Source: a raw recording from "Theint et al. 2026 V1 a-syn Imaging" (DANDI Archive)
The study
Lewy body dementias involve alpha-synuclein aggregates in cortical neurons and impaired visual perception. The authors inject primary visual cortex (V1) of Thy1-jRGECO1a mice with alpha-synuclein pre-formed fibrils, which seed aggregates, or a control solution, and image the awake mice through a cranial window over the following months.

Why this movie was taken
It is one of many recordings of spontaneous or grating-evoked activity. Here mouse 329, awake and head-fixed, faces a black screen 4 months after injection; the file does not say which injection it got. Two-photon imaging, upper layers of V1, 85 µm deep. jRGECO1a brightens in neurons and their processes when they fire; it does not report aggregates. Left: fluorescence, fixed contrast. Right: dF/F in the same field against each pixel's 30th percentile, 0% black to +60% white; faint flickering grain is photon noise. Excerpt of 600 of 3000 raw frames (10 Hz), 4 averaged per frame: 150 frames, 0 to 59.6 s, about 0.4 s apart, so faster events are blurred. Rigidly aligned; motion in depth remains, bleaching uncorrected. Pixels 1.1 µm; no scale bar or clock. The picture may be rotated or mirrored.

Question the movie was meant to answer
What spontaneous activity, if any, occurs in this field without visual stimulation, and where and when?

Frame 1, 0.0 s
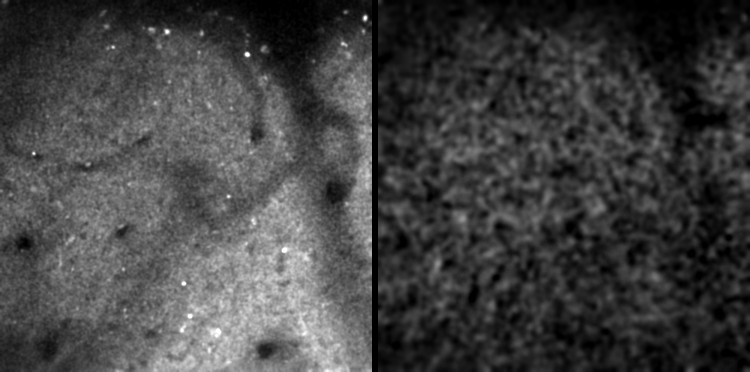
At 85 µm below the V1 surface, the field is mostly neuropil, a felt of dendrites and axons at about the layer 1 to layer 2 border. Excitatory neurons express jRGECO1a under Thy1, so the even glow is the summed calcium signal of many fine processes, including apical tufts of deeper pyramidal cells. Few, if any, cell bodies stand out. Blood vessels carry no indicator: small dark spots and short streaks are probably vessels crossing the plane, and the broad dark bands are probably shadows of larger vessels above. The fixed bright specks are probably indicator trapped in lysosomes, as is known for jRGECO1a (PMC4846379), or autofluorescent lipofuscin; they cannot be read as synuclein aggregates.

When neurons fire, calcium enters through voltage-gated channels and the indicator brightens within tens of milliseconds. It fades fast in Thy1-jRGECO1a lines, with a half-decay of about 110 to 180 ms after a visual response (PMC6181368), so a brief burst can come and go within one or two of these frames. With a black screen, activity should come mainly from recurrent cortical, thalamic and arousal-related input.

At this moment no neuron or process is clearly firing. The dF/F map shows a patchy elevation of roughly 10% through the neuropil, somewhat stronger in the upper and central tissue, with no sharply outlined cell or dendrite. It could be low shared activity, but uncorrected bleaching or a small depth shift could also raise it.

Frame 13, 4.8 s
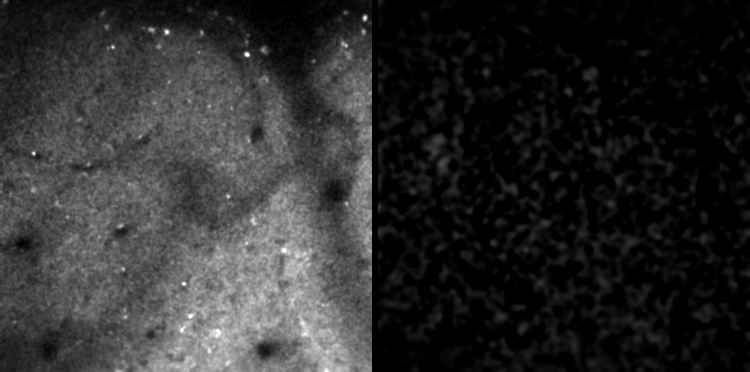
The neuropil shows no distinct burst over these five seconds, only a signal that wavers across the whole field. dF/F drops by 1.2 s, recovers almost fully by 2.0 s, sinks by 3.2 s, rises a little at 4.0 s and is close to baseline at 4.8 s. Because it recovers between dips, bleaching alone cannot explain it, although bleaching may add to the overall decline.

Synaptic input and spikes shared by many fine processes could produce this, with calcium then being pumped out as the drive falls. In V1 of other mice, neuropil fluctuations are coherent over at least 200 µm (PMC5519560), and shared signals often follow arousal or movement, but neither was recorded here. Slight brain movement in depth would also dim or brighten everything together; the same vessels and specks stay in view, which rules out only a large shift.

At 3.6 s two small profiles brighten by about 20% over their surroundings and are nearly gone at 4.0 s. One, in the lower bright tissue, surrounds a cluster of fixed specks and has a short process, so it is probably a neuron carrying lysosomal indicator; the other, in the left-hand tissue between two small vessels, is weaker and ring-like. Both fit brief calcium transients. The small spots on the left side at 1.6 and 2.4 s lie in different places and do not last.

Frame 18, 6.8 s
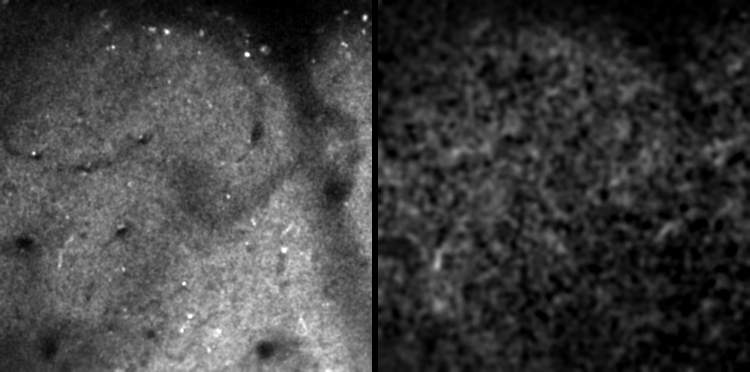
The neuropil signal rises again, and individual cells and processes brighten with it. At 5.2 s two compact spots appear. One, in the left-hand tissue, keeps its place at 5.6 s and is gone by 6.0 s, a course that fits a calcium transient in a small soma or a dendrite cut across by the plane. It sits on a fixed speck, so some focus change is possible. The other is the speck-bearing profile of the lower bright tissue, which was also bright at 3.6 s. It brightens by about 20% over an area the size of a cell body, with a tapering process, and fades by 5.6 s. Lysosomal indicator is bright and largely unresponsive and lies inside neuronal somata (PMC4846379), so specks within this profile do not argue against firing.

The shared signal climbs at 5.6 s, dips at 6.0 s, then is highest at 6.8 s, mainly in the upper, central and left-hand tissue. Two thin, widely separated segments now show in the raw fluorescence as well, one faintly raised at 6.4 s. They look like stretches of dendrite or axon, perhaps active along with the wider neuropil.

The vessels keep their contrast at 6.8 s and the fixed specks vary no more than usual, so there is no sign of a large depth shift. A shift of a micron or two could still bring such thin processes into the plane.

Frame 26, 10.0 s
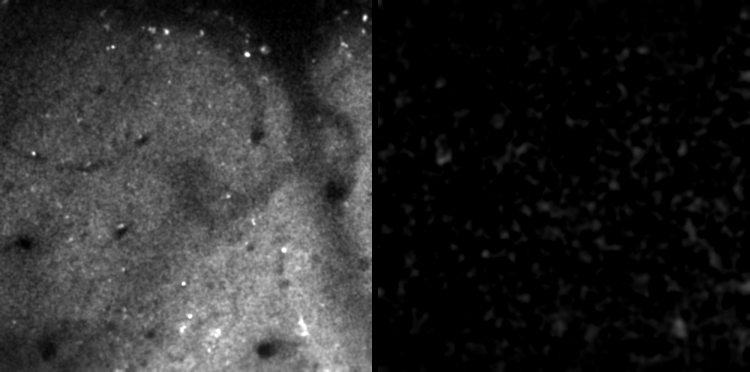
The neuropil settles back toward quiet, with no burst. Its shared signal falls from 6.8 s to a low between 7.6 and 8.4 s, recovers slightly at 8.8 and 9.6 s, then drops to near baseline within one 0.4 s step. Reduced common input followed by calcium clearance could explain both falls, since the indicator in Thy1-jRGECO1a mice can halve in about 110 to 180 ms (PMC6181368). Slight movement in depth is not excluded.

The two thin processes seen at 6.8 s have largely vanished by 7.2 s. That is fast enough for a brief calcium transient, and equally fits processes that slid through the plane.

A better candidate for local activity is a compact spot near the edge of the brighter tissue: it rises by about a quarter at 8.0 s, is weaker in the same place at 8.4 s and almost gone by 8.8 s, probably a calcium transient in a small soma or dendrite. At 10.0 s, when almost everything else is dark, the irregular structure in the lower bright tissue is slightly brighter than its surroundings, perhaps a weak transient. Another spot, at 9.6 and 10.0 s, lies beside a vessel and is less certain.

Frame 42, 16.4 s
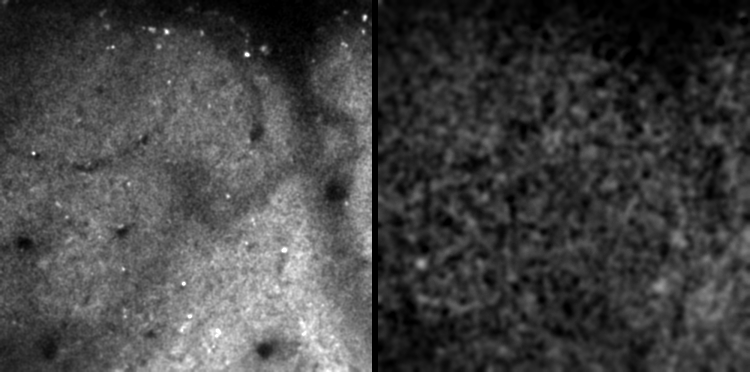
A small left-hand neuron and a pyramidal-like neuron in the lower bright tissue give the clearest signs of firing so far. At 14.4 s a compact profile about 12 µm wide brightens by some 30% among quiet neuropil, in the same place as the ring-like profile at 3.6 s, and is nearly gone by 14.8 s. Its size and repeated place favour a soma over a passing process.

At 15.6 s a thin oblique process near the lower tissue edge lights up while the neuropil is at its lowest for several seconds, probably an active dendrite. At 16.0 s a bright profile about 15 µm across appears beside the narrow vessel slit, with a tapering upper process, and fades in place at 16.4 s. This shape suggests a small pyramidal soma with its apical dendrite; filling of the slit by displaced tissue would not be expected to outline a cell.

The neuropil wavers weakly until 15.6 s, then rises. The rise begins at 16.0 s in the lower bright tissue and the shadowed flank beside it, and by 16.4 s spreads across the field, still strongest at that flank, which is tissue seen through a vessel's shadow. Regional input spreading to its neighbours could do this. The vessels hold their contrast, although slight tilting in depth is not excluded. The spot on the left side at 16.4 s lies elsewhere, so it is not a repeat.

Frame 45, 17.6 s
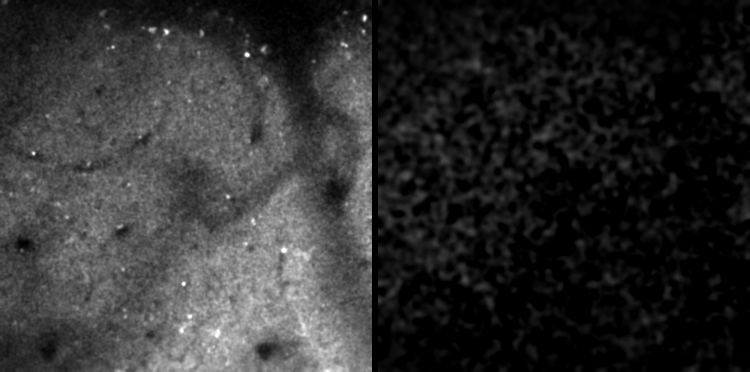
The neuropil shows its strongest shared rise so far, and it looks like neural activity continuing from 16.4 s. At 16.8 s the signal climbs to about 20% above baseline across much of the tissue, and the tissue under the broad vessel shadow rises in proportion, as expected if it is ordinary neuropil dimmed by a vessel above. The vessels themselves keep their contrast and the fixed specks change little, so there is no sign that the plane has moved much. Compared with 16.4 s, the upper and left-hand tissue has caught up with the lower flank, where the rise began.

Many fine processes were probably driven together by common cortical or arousal-related input. Their signal then falls to about half by 17.2 s and is near baseline at 17.6 s. This is slower than the indicator alone, so the drive probably wanes over several hundred milliseconds rather than stopping at once. The weak remainder lies mainly in the upper and left tissue, so the fall is uneven. A small depth movement may still contribute.

No soma or dendrite stands out sharply at the peak. The cell beside the vessel slit, bright at 16.0 s, is fading into the raised neuropil and is no longer distinct by 17.2 s. The compact spot at 16.4 s does not persist, and a faint one at 17.2 s lies elsewhere.

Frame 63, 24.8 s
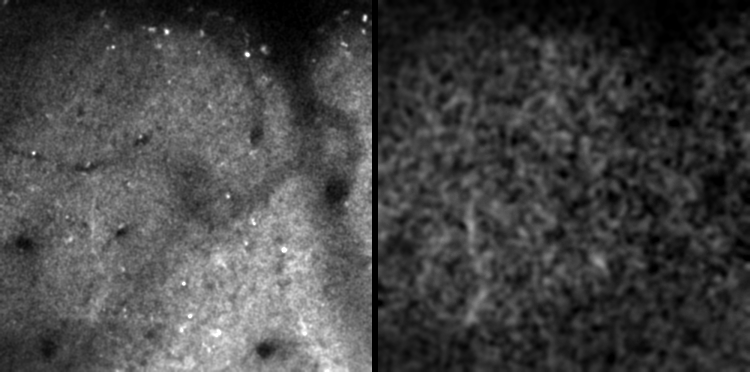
The strongest event in this stretch comes at 20.0 s, when the irregular structure in the lower bright tissue brightens as a compact triangular body, in both fluorescence and dF/F. Neighbouring neuropil stays low and the vessels look unchanged, so this is probably a calcium transient in a superficial pyramidal soma. It rises by about a fifth over its surroundings and is almost back to baseline at 20.4 s, fast enough for a brief burst in these mice. Two smaller spots in the left-hand tissue also appear at 20.0 s.

The neuropil then fluctuates weakly and unevenly: the lower bright tissue and its flank are raised at 21.2 and 21.6 s, and the rest of the field at 22.4 s. This could be regional input, but slight tilting of the brain would also raise opposite sides in turn.

At 24.8 s nearly the whole field rises, and an elongated dendrite-like process appears in two aligned stretches in the left-hand tissue. The fixed specks and the long left-hand vessel look as usual, so shared input to many fine processes is the simpler reading of the rise. The process may be a dendrite active with it, or one brought into the plane by a shift too small to alter the vessels.

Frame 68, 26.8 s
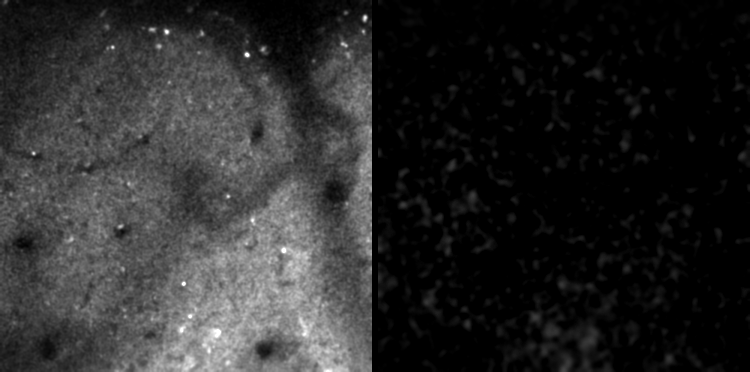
The pyramidal-like neuron beside the vessel slit in the lower bright tissue probably fires again. At 25.2 s it stands out in the place and shape seen at 16.0 s, a rounded body with an upward process, about a quarter brighter than its surroundings, and it is nearly gone by 25.6 s. The slit seems to close and reopen because the cell overlying its end brightens and fades. Another compact patch just above it rises at 25.6 s.

The neuropil falls back to quiet in steps rather than as one smooth decay: still high at 25.2 s, lower at 25.6 s, partly recovered at 26.0 s, then down to near baseline by 26.8 s. Renewed common input could explain the recovery. The last drop, within one 0.4 s step, is not too fast for calcium clearance and this indicator, which halves in about 110 to 180 ms in Thy1-jRGECO1a mice (PMC6181368). The fixed specks do vary more than usual at 26.8 s, so some movement in depth probably adds to it.

The elongated process is gone by 25.2 s; a brief transient and a passage through the plane remain equally possible. A faint spot at the left tissue edge stays in place at 25.2 and 25.6 s and could be an active dendrite.

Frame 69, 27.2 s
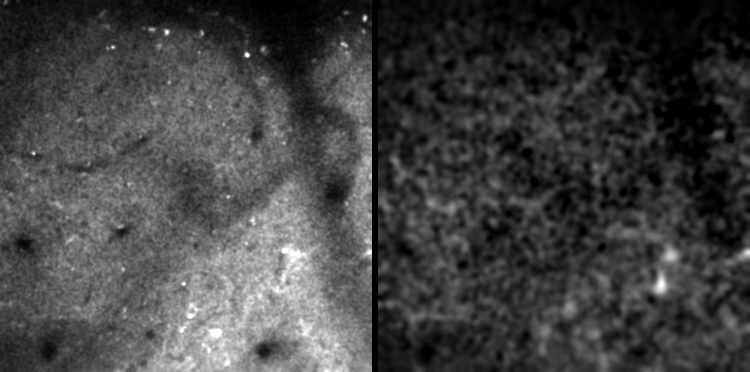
The pyramidal-like neuron beside the vessel slit fires most strongly here, while the neuropil brightens across most of the field within one 0.4 s step. The teardrop-shaped structure is this cell, in the same place as at 16.0 and 25.2 s: a body about 15 µm across with a dim centre, probably the nucleus, and a tapering upper process, roughly a third brighter than its surroundings. A burst of spikes would fill soma and proximal dendrite together like this. The vessel slit looks filled because the cell overlies its end.

A second compact patch above it and a streak at the far tissue edge light up at the same moment, in both dF/F and raw fluorescence. The patch could be another neuron or part of the same dendrite, and the streak is probably a dendrite. The local surge in the lower bright tissue, stronger than anywhere else, suggests these cells and their neighbours share an input.

The long left-hand vessel keeps its contrast and the fixed specks vary little more than usual, so a depth shift is not needed to explain this, although a small one cannot be excluded.

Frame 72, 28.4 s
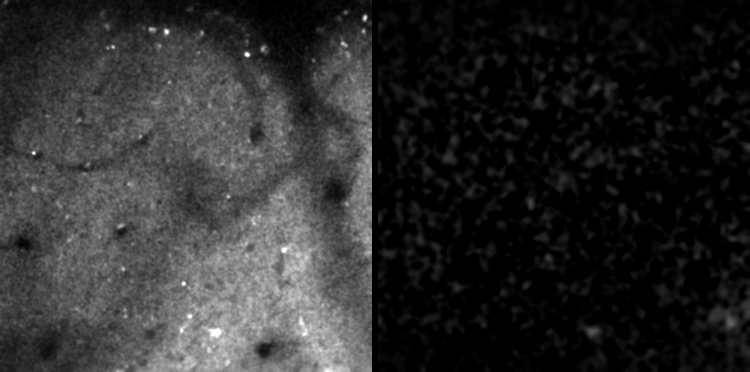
The pyramidal-like neuron beside the slit stays active after the first neuropil fall. At 27.6 s its body and upper process are almost as bright as at 27.2 s, in the same place, while the patch above it has faded; by 28.0 s it has merged with its surroundings. Since this indicator halves in under 200 ms in such mice (PMC6181368), staying bright for 0.4 s suggests continued spiking rather than slow decay. The streak at the tissue edge weakens but also remains through 28.0 s, supporting an active dendrite.

The neuropil's shared signal falls at 27.6 s, partly recovers at 28.0 s and is near baseline by 28.4 s, so the tissue ends quiet.

At 28.0 s the speck-bearing cell of the lower bright tissue brightens, as at 3.6 and 5.2 s, again as a cell-sized profile with a process, and a weaker trace remains at 28.4 s. The signal surrounds the specks rather than coming from them alone, so firing explains it better than a speck moving through focus. A small patch near the far lower edge persists at 28.0 and 28.4 s; local dendritic activity or displaced tissue could explain it.

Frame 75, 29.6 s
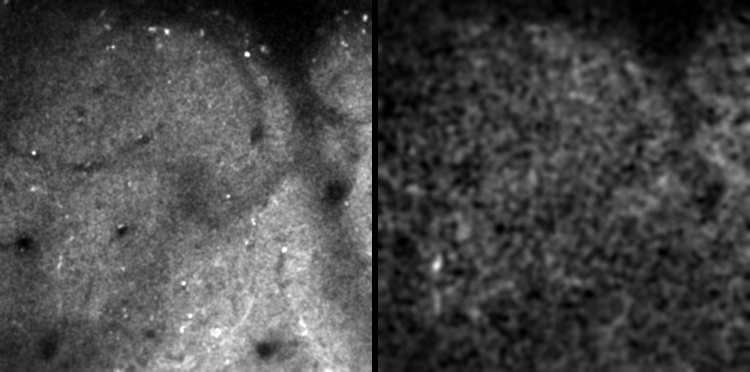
The neuropil first falls to its quietest so far, with almost no signal at 28.8 s and only a faint patch in the lower bright tissue at 29.2 s, then brightens across nearly the whole field within one step at 29.6 s. Shared cortical or arousal-related input could raise calcium in many fine processes that fast.

Individual processes also appear. In the left-hand tissue, a thin dendrite-like process shows as two aligned stretches in both fluorescence and dF/F, in the same place as the one at 6.8 s and not that of 24.8 s, so it is probably one dendrite seen twice. A fine curved process in the lower bright tissue is clear in fluorescence but only weakly raised in dF/F.

Movement cannot be excluded here. The smaller vessels keep their contrast, but the dark vessel band beside the upper tissue brightens by about a fifth, slightly more than the neuropil, although it holds little indicator of its own. Fluorescent tissue shifting into the plane would do that, and could also reveal the processes. No soma clearly fires.

The small patch near the far lower edge is gone by 28.8 s.

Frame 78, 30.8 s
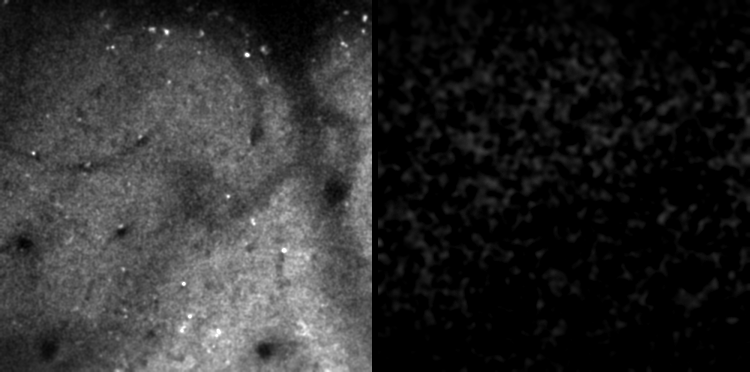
The neuropil stays raised at 30.0 s, then drops steeply at 30.4 s and is near baseline by 30.8 s. The fall is uneven: the lower bright tissue already dims at 30.0 s, while a weak remainder lingers in the upper and central tissue. Waning common input and calcium clearance could produce the decline, but tissue tilting in depth could too.

More fine processes appear at 30.0 s: a thin oblique one in the upper tissue, a streak beyond the broad shadow, and a short, bright bent one at the top of the lower bright tissue, seen in both fluorescence and dF/F. They are probably pieces of dendrite or axon. The upper stretch of the left-hand process stays in place from 29.6 s, somewhat weaker, which is compatible with a calcium transient.

The bent process and the left-hand one, far apart in the field, are the same pair that appeared at 6.8 s. Two unrelated dendrites could share an input, but a plane returning to the same slightly shifted depth would reveal both together. The fixed specks vary more than usual at 30.0 s, which favours such a shift, perhaps alongside real activity. All these processes vanish by 30.4 s. No soma clearly fires.

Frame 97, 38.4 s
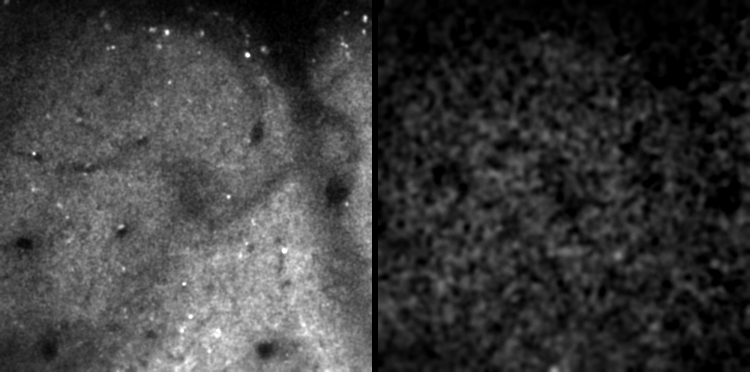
Several neurons in the lower bright tissue probably fire in turn while the neuropil stays low. The pyramidal-like cell beside the vessel slit brightens at 32.8 s and holds at 33.2 s, about a fifth above its surroundings and in the place of its earlier transients. A compact spot just above it follows at 33.6 s, perhaps its dendrite or a neighbour. The speck-bearing cell builds from 34.0 s to a peak of about a quarter at 34.8 s and fades by 35.2 s, when a small spot beside it brightens. At 36.8 s another speck-bearing profile nearby lights up as a triangular body about 12 µm wide, weaker at 37.2 s. The brightening surrounds the specks in cell-shaped outline, which a focus change of the specks alone would not produce.

The neuropil is almost dark at 31.6 s, faintly raised at several times up to 36.8 s, most at 32.8 s, and near baseline by 38.0 s. It then brightens across nearly the whole field within one step at 38.4 s. Common cortical or arousal-related drive could do this. The fixed specks vary more than usual at 32.8, 34.0 and 38.4 s, so slight depth movement may contribute at those moments, but the cell transients also continue in neighbouring frames.

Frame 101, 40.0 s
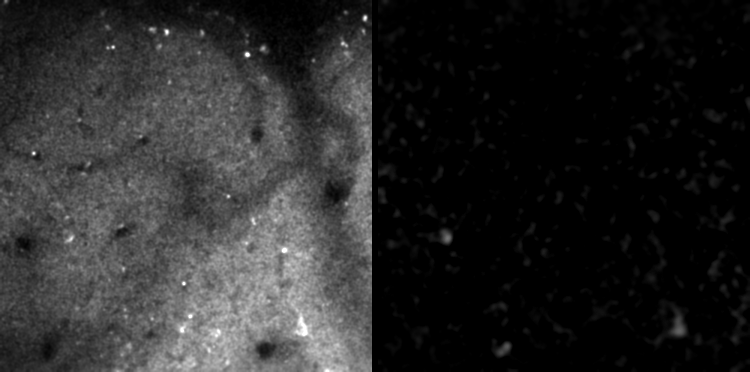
The small left-hand neuron fires here, the clearest local event so far. Between two small vessels, in the place where a profile brightened at 3.6 and 14.4 s, a compact spot appears at 39.2 s with a short tail, becomes about 60% brighter relative to its surroundings at 39.6 s, and fades in place by 40.0 s. In the raw fluorescence it peaks as a partly ring-like profile about 12 µm wide, probably a soma with a dim nucleus. Rapid calcium entry followed by clearance fits this course. It starts while the neuropil is steady and outlasts the field-wide drop, so shared brightening cannot explain it.

A second process near the lower tissue edge, teardrop-shaped with a thin oblique tail, lights up as strongly at 39.6 s and leaves a trace in place at 40.0 s. It lies along the process seen at 15.6 s, so it is probably an active dendrite or small cell. At 40.0 s the triangular cell in the lower bright tissue also brightens by about a sixth, in the place and shape of its transient at 20.0 s.

The neuropil is level at 38.8 and 39.2 s, rises at 39.6 s, then collapses to baseline in one step. The fixed specks are unusually steady at 40.0 s, so withdrawal of shared input with fast clearance is more likely than movement.

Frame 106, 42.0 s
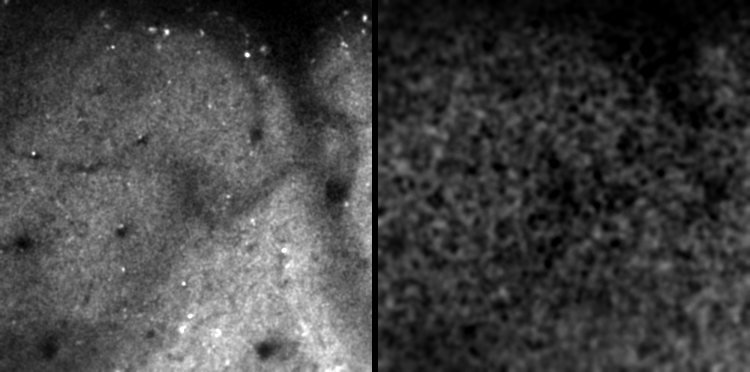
A series of neurons in the lower bright tissue fires here. The speck-bearing cell that brightened at 36.8 s lights up again at 40.4 and 40.8 s, disappears at 41.2 s and returns at 41.6 s, each time with the same cell-sized outline and about a fifth to a quarter above its surroundings. Repeated firing explains this better than focus, because the signal surrounds the specks and keeps the shape of a soma. The specks elsewhere vary more than usual at 40.8 s, so its amplitude in that frame is less certain.

At 41.2 s a compact body beside the triangular cell becomes about a third brighter, while several thin, straight processes appear around it; the body leaves a weaker trace at 41.6 s and the processes are gone. Together they resemble an active neuron with dendrites or neighbouring dendrites, in a patch of tissue where the neuropil is raised at the same moment.

The left-hand neuron finishes its transient: its signal almost merges with the neuropil at 40.4 s and is gone by 41.2 s.

The neuropil flickers weakly until 41.6 s, then rises across most of the field at 42.0 s. The vessels and specks look as usual then, so shared input is the simpler explanation, with a small depth shift not excluded.

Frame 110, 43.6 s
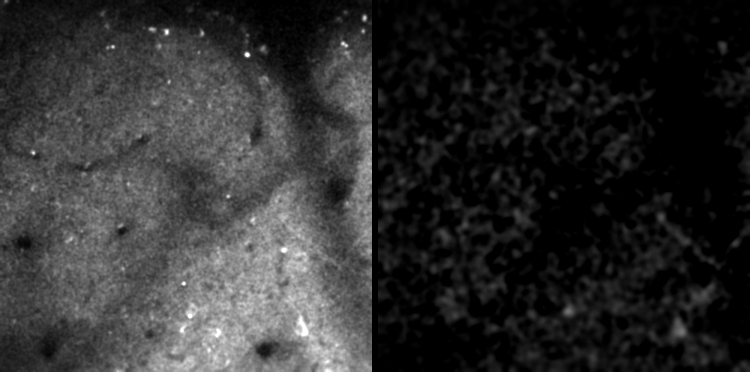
The triangular cell in the lower bright tissue fires again. At 43.2 s it becomes a bright, triangular profile in both fluorescence and dF/F, with a thin process running from its tip, while most neuropil is dimming. At 43.6 s it fades in place with its outline still visible. It rises by about a fifth over its surroundings, as it did at 20.0 and 40.0 s, and the repeated shape and place fit a small pyramidal soma better than a change of focus.

The neuropil stays raised to 42.8 s, then drops within one step, leaving a remainder in the lower bright tissue. Common input may be waning unevenly. The fixed specks vary more than usual at 42.8 and 43.6 s, so slight movement in depth may also contribute, and the arc beside the bright tissue at 42.8 s may be displaced tissue or a fine process.

At 43.6 s a thin, beaded process appears in dF/F at the flank of the bright tissue, with a short segment angled toward its far end. It is probably an axon or fine dendrite, active or newly in plane. A small spot also brightens by about a fifth in the place where one appeared at 35.2 s; it lies on a fixed speck, so either a small cell or a focus change is possible.

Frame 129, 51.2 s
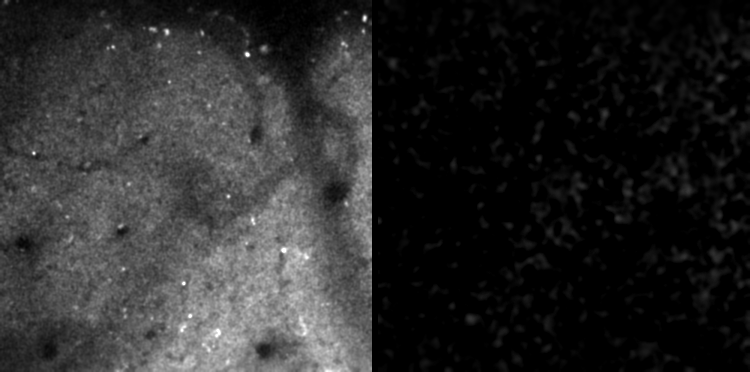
A neuron or thick dendrite at the lower edge of the bright tissue probably fires twice in quick succession. A compact, elongated profile there becomes about 30% brighter than its surroundings at 45.2 s, falls most of the way back at 45.6 s, and returns to the same brightness at 46.0 s, with weaker traces to 47.2 s; it is gone by 48.8 s. Two spike bursts about 0.8 s apart would fit, since the indicator clears quickly enough to separate them. The field edge cuts the profile off, so soma and dendrite cannot be told apart.

A small spot in the left-hand tissue, the one active at 5.2 s, brightens at 44.4 to 44.8 s, at 46.4 to 46.8 s, most strongly then, and at 49.2 s. Its signal is slightly wider than the fixed speck it sits on and leans to one side, so a small soma or dendrite firing repeatedly is likely, although focus changes are harder to exclude here.

The neuropil rises across nearly the whole field at 44.8 s, is near baseline by 45.6 s, and rises again weakly at 46.0 s, mainly in its lower two-thirds. After that it stays low to 51.2 s. Part of this darkness may be slow bleaching or drift, because baseline fluorescence is now a few percent below its starting level. The thin beaded process is gone by 44.8 s, so its activity remains unproven.

